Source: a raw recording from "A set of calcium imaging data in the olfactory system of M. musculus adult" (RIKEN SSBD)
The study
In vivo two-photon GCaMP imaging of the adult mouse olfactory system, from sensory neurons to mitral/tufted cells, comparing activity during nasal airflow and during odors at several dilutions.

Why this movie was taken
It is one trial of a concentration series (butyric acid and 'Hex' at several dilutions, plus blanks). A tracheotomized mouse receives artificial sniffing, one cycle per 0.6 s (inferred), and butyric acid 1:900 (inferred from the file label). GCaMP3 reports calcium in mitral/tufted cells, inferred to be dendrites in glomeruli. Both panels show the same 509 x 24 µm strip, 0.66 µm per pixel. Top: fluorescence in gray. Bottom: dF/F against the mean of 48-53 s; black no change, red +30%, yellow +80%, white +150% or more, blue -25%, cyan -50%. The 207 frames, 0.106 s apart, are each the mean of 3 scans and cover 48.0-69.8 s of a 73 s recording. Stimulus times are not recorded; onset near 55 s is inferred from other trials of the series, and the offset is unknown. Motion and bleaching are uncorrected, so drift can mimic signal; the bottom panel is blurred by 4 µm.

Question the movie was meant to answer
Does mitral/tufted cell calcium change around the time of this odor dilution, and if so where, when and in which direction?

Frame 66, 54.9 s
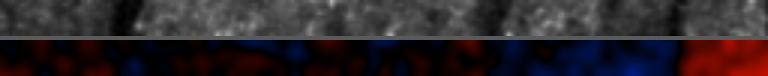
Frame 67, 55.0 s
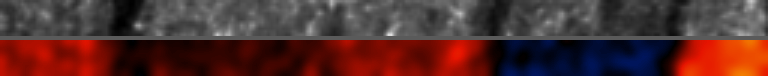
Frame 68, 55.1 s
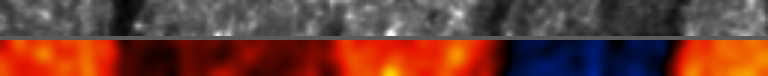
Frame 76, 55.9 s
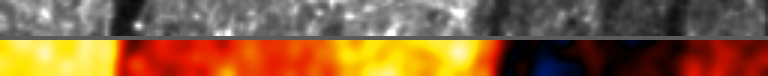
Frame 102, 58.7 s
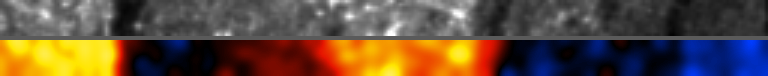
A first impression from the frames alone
Brief strong excitation is followed by about 13 s of lowered calcium without sniff pulses. Seen: calcium jumps at 54.9 s, peaks near 65% by about 55.4 s, is below baseline by 56.7 s and stays about 15-17% low to the end. The notes measured pre-odor sniff pulses of about 5% here, nearly absent afterwards, while other glomeruli keep pulsing. The decrease does not relax as the excited neighbours run down from about 100% and 80% to near baseline, so inhibition scaled to their ongoing activity fits poorly. Known: strongly driven sensory neurons can adapt or enter depolarization block, and periglomerular GABA can act presynaptically. Inference: a sensitive receptor channel is driven hard, then its airflow-locked input or the cells' reply to it is silenced. The notes say the same glomerulus recovers from about 63.5 s at 1:8100, which suggests that the duration depends on dose.

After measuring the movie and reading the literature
Butyric acid excites, then silences, one glomerulus
In all three butyric acid trials from one mouse, one smell-processing unit was strongly active for about 1.5 seconds and then lost nearly all of its normal response to each sniff; the response came back clearly only in the trial with the weakest dilution.

What cannot be tested comes first: no sensory axon, glutamate or drug data exist, there is one mouse and one trial per dose, and the doses probably ran in descending order. The cause is therefore inferred.

What is seen is firm. In 3 of 3 butyric acid trials, and in neither the one blank nor the one Hex trial, the right-end glomerulus bursts and then drops below baseline with almost no sniff pulses. At 1:900 it peaks at +134% (+66% on the movie's scale), is below baseline by about 56.4 s, and stays at -31 to -36% (-15 to -17% on the movie's scale). Pulses fall from 12-14% to at most 1.2% over 57.5-67.5 s, close to the noise of the same fit at other frequencies, with a small 3.1% return at the end. This plateau is below the lowest pre-odor trough.

Processing is unlikely to have produced it. Three-scan averages leave more than five frames per sniff, other compartments pulse in the same frames, and an equally dim glomerulus shows pulses. Dimming is even, texture is kept, and the shift is at most 0.04 µm. Axial motion cannot be measured directly. The narrow strip hides other glomeruli, and the 70 s end cuts off recovery.

Recovery is ordered with dilution: about 63.5 s at 1:8100, barely begun by 70 s at 1:900, not seen at 1:100. Inhibition scaled to visible neighbours fits poorly, since they rise most at 1:8100, where silence is shortest. The preferred reading is lost sensory drive, by adaptation or depolarization block, about 60%. Local inhibition remains open.

Several measurements weaken this. The late overshoot at 1:8100 is not private: pulses grow 2.3-2.9-fold in three neighbours, against 3.3-fold here. At 1:100, two neighbours keep only about 0.4 of their normal pulses. After Hex this glomerulus also undershoots, with half-size pulses, and during Hex two unexcited compartments lose their pulses, so there is more than one route to pulse loss. Resting brightness falls across trials, and C4 drifts to -26% late at 1:8100.

The nearest paper opened, PMC8369031, already predicts that sensitive sensory neurons signal only the onset of a sniff series and then go silent; PMC8059884 shows glutamate adapting more and losing sniff locking at higher concentration. What is left is an in vivo example in one glomerulus in which the resting airflow response is lost too, for longer than the inferred odor, with re-excitation in one of three trials. Lecoq 2009 and the probable source paper were not readable and may contain it. Randomized doses with sensory axon or glutamate imaging would decide.

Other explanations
1. Local inhibition inside the glomerulus, including GABA on sensory terminals (about 20%). For: NMDA/AMPA block reduced adaptation of the glutamate signal in a published study. Against: silence outlasts the inferred offset by about 6 s at 1:900 while the tuft is at floor; GABA-B block left mitral/tufted suppression intact in that study; Hex excitation did not evoke it. Not tested here.

2. Inhibition from neighbouring glomeruli (about 10%). For: neighbours are active; during Hex C4 and C5 lose their pulses (15 to 1%) without prior excitation, so another route to pulse loss exists in this field (its cause is unknown too). Against: at 1:900 G6 is at floor when neighbours are near baseline; neighbour dF is largest at 1:8100, where silence is shortest, and G6 recovers there with neighbours 24-56% up. Glomeruli outside the strip are unseen.

3. Block or after-hyperpolarization in mitral/tufted cells (about 8%). For: excitation comes first; a milder undershoot follows Hex. Against: a blocked, depolarized dendrite should not be below resting calcium (inference), and 13 s is long after a 1.5 s burst.

4. Motion, focus, bleaching, display or averaging (about 2%). Against: even dimming, kept texture, pulse loss at brightness where pulses are detectable elsewhere, 3 of 3 repeats. Axial motion is not directly measurable.

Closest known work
Nearest opened: PMC8369031 (review). Same: high concentration makes sensory neuron firing brief, and sensitive neurons are predicted to signal only the onset of a sniff series and then stay silent. Left over here: the in vivo mitral/tufted case, loss of resting airflow pulses, and return in one trial. Differs: in vitro data and prediction; terminal calcium mostly tonic.

PMC8059884 (opened, passages): glutamate onto mitral/tufted cells adapts more and loses inhalation locking at higher concentration; suppression usually comes with less glutamate. Differs: passages read show no silence lasting past the odor.

PMC8578712 (opened, passages): suppression survives GABA-B block. Differs: no long silence in passages read.

PMC11908152 (preprint, opened, passages): sensitive glomeruli respond less at higher dose, attributed to inhibition and not to rapid adaptation. Differs: smaller excitation, not silence.

PMC7335155 (opened, passages): antagonism in mixtures. PMC6397952 (opened, passages): concentration-change cells; different timescale.

Lecoq, Tiret and Charpak 2009 (PMC6666444): tried, not in the open collection. By title, peripheral adaptation at high odor concentration in glomeruli; probably closest of all, unread.

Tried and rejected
Neighbour-scaled inhibition as main cause: disfavoured by timing and size. Motion or focus: disfavoured. Brightness too low to see pulses: rejected, G1 is as dim and pulses. Averaging: 3-scan means are 0.106 s apart against a 0.6 s cycle, so they cannot remove the pulse, and neighbours in the same frames keep it. 'No pulses to the end': narrowed, 3.1% return. 'First responder': about one frame at most. 'Silent compartment': wrong. My earlier use of the overshoot as specific support was weakened by a check. The last printed lines of checks, including a black-level test, were cut off and are not used. A check failed and was rerun as a check. Lecoq 2009 unavailable. All ten searches used.

